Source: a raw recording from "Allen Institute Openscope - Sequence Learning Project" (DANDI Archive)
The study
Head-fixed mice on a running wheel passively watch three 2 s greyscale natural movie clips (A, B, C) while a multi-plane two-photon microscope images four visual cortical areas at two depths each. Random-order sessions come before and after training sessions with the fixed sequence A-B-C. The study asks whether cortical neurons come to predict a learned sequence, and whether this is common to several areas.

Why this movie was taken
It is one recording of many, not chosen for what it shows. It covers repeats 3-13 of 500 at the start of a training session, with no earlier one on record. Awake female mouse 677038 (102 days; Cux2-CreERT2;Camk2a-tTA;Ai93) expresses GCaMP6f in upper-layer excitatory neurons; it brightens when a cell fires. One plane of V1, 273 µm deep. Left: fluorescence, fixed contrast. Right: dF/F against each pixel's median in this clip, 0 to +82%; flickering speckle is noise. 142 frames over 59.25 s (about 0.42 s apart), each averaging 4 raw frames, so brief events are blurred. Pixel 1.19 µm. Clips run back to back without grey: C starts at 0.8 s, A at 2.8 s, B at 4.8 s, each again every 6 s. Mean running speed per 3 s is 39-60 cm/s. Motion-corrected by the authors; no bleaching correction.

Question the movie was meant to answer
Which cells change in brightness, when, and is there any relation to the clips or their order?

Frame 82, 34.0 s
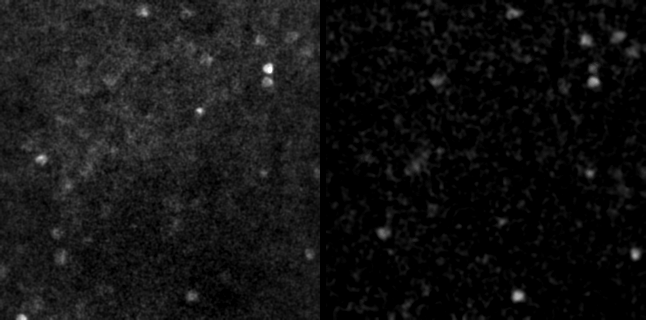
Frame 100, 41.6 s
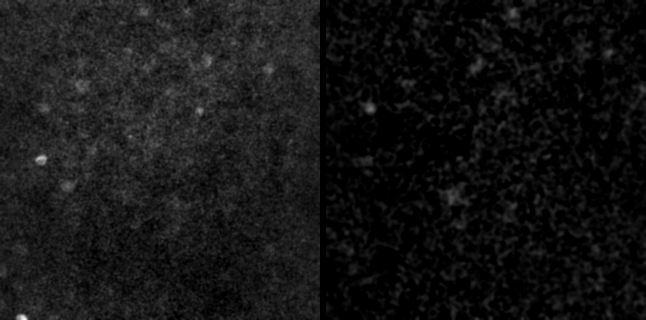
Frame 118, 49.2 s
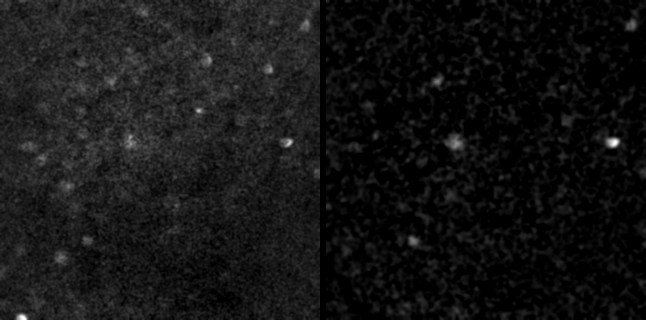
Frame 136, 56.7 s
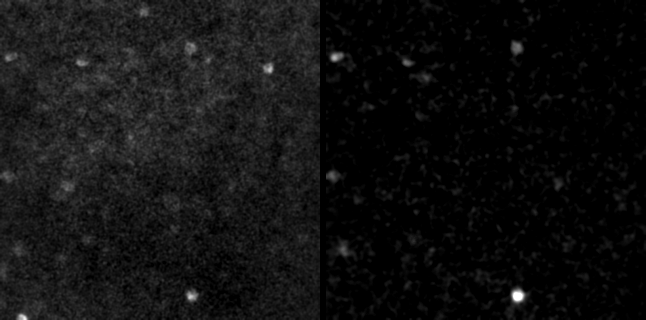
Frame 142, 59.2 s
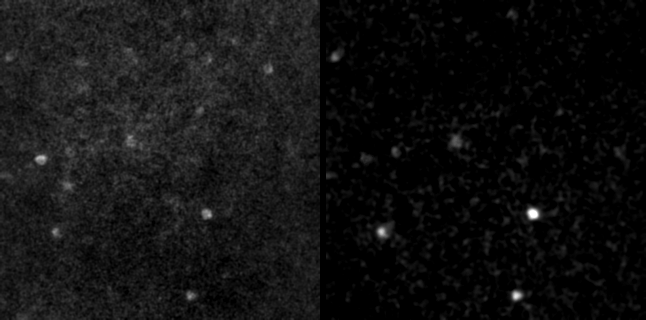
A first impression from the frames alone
Cells tuned to different clips drop out and return over a shared slow window. Frames and notes: the lower-field soma misses the Bs near 41.6 and 47.6 s and returns at 53.8 s. The bottom late-C/A soma is strong at 31.9-34.0 s, not clear at 38.7-45.4 s and strong again at 50.4 s. The high-standing upper soma is bright until about 37 s, dim at 40-45 s and bright again at 53.8-57 s. Other cells behave oppositely: a flank soma begins answering B onset at 41.2 s, and the dendrite-loading cell has a large event at 45.4-47.5 s. Their clip preferences differ, so lost drive from one clip cannot explain all of this. Inference: a slow state lasting roughly 10-15 s may gate which ensemble expresses the clip response; running was steady through the main dropout. A reversible axial shift would also exchange cells and is the main rival.

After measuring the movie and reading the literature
A modest shared lull among V1 cells
Several mouse visual cortex cells stop answering a repeated film clip for about ten seconds and then respond again, and somewhat more cells than chance predicts do so together around 40-46 s, though the excess is small, depends on the analysis, and is compatible with ordinary shared fluctuation.

What is not shown comes first: the cause of the lapses is untested. Pupil, face motion, sister planes, a depth stack and the other 487 or so repeats are not in the files supplied.

In mouse V1 a cell often answers a repeated clip at a fixed moment but skips some repeats. The first reader saw cells of different clip preference lapse together around 40 s and return, while two others became active. The individual events are real: the lower B cell answers four Bs, misses two and returns at full size (peaks 830, 98, 88, 836; noise 34), and the upper cell is silent from about 38 to 47 s. Their gaps overlap but end over a 6 s range.

Is it more than chance? My first tests, shifting each cell's record in a circle, found no excess. They were unfair: activity falls through the clip, and wrapping its busy start onto its quiet end creates artificial lapses. A fairer test keeps each cell's first and last active times and shuffles its gaps between them. Long gaps then cover 40-46 s in about 20-22 of 60 cells against 16-17 expected (p 0.018 or lower). Searching every window finds the same one, with corrected p from 0.015 to 0.34 by threshold, and it persists without the named cells. So a modest shared lull, some 4-5 extra cells, is probable but not firm. Peak cover over the whole clip was unremarkable.

The second half of the claim, another ensemble switching on, is not general: 0 of 56 cells were active only in that window. Activity also declines over the clip, 35 of 56 cells being weaker late (p 0.006), with 21 clearly falling and 6 rising.

A reversible depth shift is unlikely. Fifty never-active somata keep their brightness through 40-48 s, whereas a modest blur would dim them by about a fifth. Active somata do dim, as expected if they fire less. Running was steady.

Averaging four frames blurs brief events and could hide weak responses, making gaps look cleaner; it would not align gaps between distant cells. The left panel has a fixed scale, so display scaling is not the source. The one-minute excerpt is the larger limit: nine full cycles cannot show whether the same cells lapse together again. Other movies gave mixed results on few cells.

Shared V1 gain with unequal coupling is established (PMC4534383), as are unstable gain with fixed timing under repeated movies (PMC8397750) and dependence on behavioural state (PMC9481246). What remains new is only this brief instance during steady running.

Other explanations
1. Coincidence among cells picked after the fact, with no shared lull: about 20%. For: unequal gap edges; lenient-threshold result weak; window first proposed from these data. Against: checks, including without the named cells.
2. State gating of specific ensembles, one off while another turns on (first reader's full reading): about 7%. For: flank and dendrite-bearing cells become active then. Against: 0 of 56 cells active only in that window, 1.0 expected; the flank cell stays on after the others return.
3. Reversible axial shift: about 3%. 50 never-active somata keep their brightness at 40-48 s (1.01, 1.00 of their own median), while a 2 px blur would lower such somata to about 0.81; inactive texture with a strict mask shows no excursion and recovery; lateral shift at most 0.15 px. Measurements the other way: a looser mask dipped at 40-48 s (reduced by masking); 82 resting somata including active ones dimmed to 0.93 at 42-48 s, 25 lower and 15 higher, and active somata to 0.79 at 40-44 s, which fits reduced activity; two bright somata, (144,12) and (61,257), dropped after 36 s, and (66,185), otherwise 317-341, was 256 once at 6-12 s. No stack, and blur is only a proxy for depth.
4. Slow one-way focus drift: may contribute to the decline. Texture correlation falls 0.84 to 0.79 with lag here; the others are nearly flat (0.632 to 0.620 at most). Against: a check.
5. Running: record gives 51-59 cm/s to about 51 s, so no change with the lull at 3 s resolution. Bleaching: 6% over the clip, cannot reverse.

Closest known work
PMC4534383 (opened, passages), nearest: V1 population variability is largely shared, as a multiplicative gain plus an additive offset coupled to cells to different degrees. Same: shared changes with unequal cell coupling. Differs: not repeats of movie clips over tens of seconds as here.
PMC8397750 (opened, passages): mouse V1 to repeated natural movies; episodes fixed in time, unstable in gain, trial-to-trial and over weeks. Same: timing kept, gain changing. Differs: timescale.
PMC9481246 (opened, passages): similarity between natural-movie repeats depends on pupil and running. Same: state changes responses across repeats. Differs: behaviour measured, electrophysiology.
PMC8397766 and PMC9033275 (abstracts only): drift across sessions; habituation on several timescales. Left as new: only this instance, a lull of about 6 s at steady running.

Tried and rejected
Circular-shift lapse tests: negative, but biased toward more expected lapses because activity falls (active fraction 0.24 to 0.07); replaced by the gap-shuffling null. Power of the new test: 6 injected cells found 32-52%, 12 found 84-96%, 18 always; the old one found 12 only 35%. Correlations among the five named cells (-0.79 to 0.89): not evidence, as they were chosen for it. Similarity of later cycles to each other: mean-subtraction forces some negative correlation, so not used as proof of one-way change. First reading of a purely one-way population decline: too strong, since active cells per cycle were 28, 28, 29, 18, 29, 28, 19, 18, 13. Cycle-gain analysis of rec_16015646 failed numerically; only frame-resolved tests were used there.

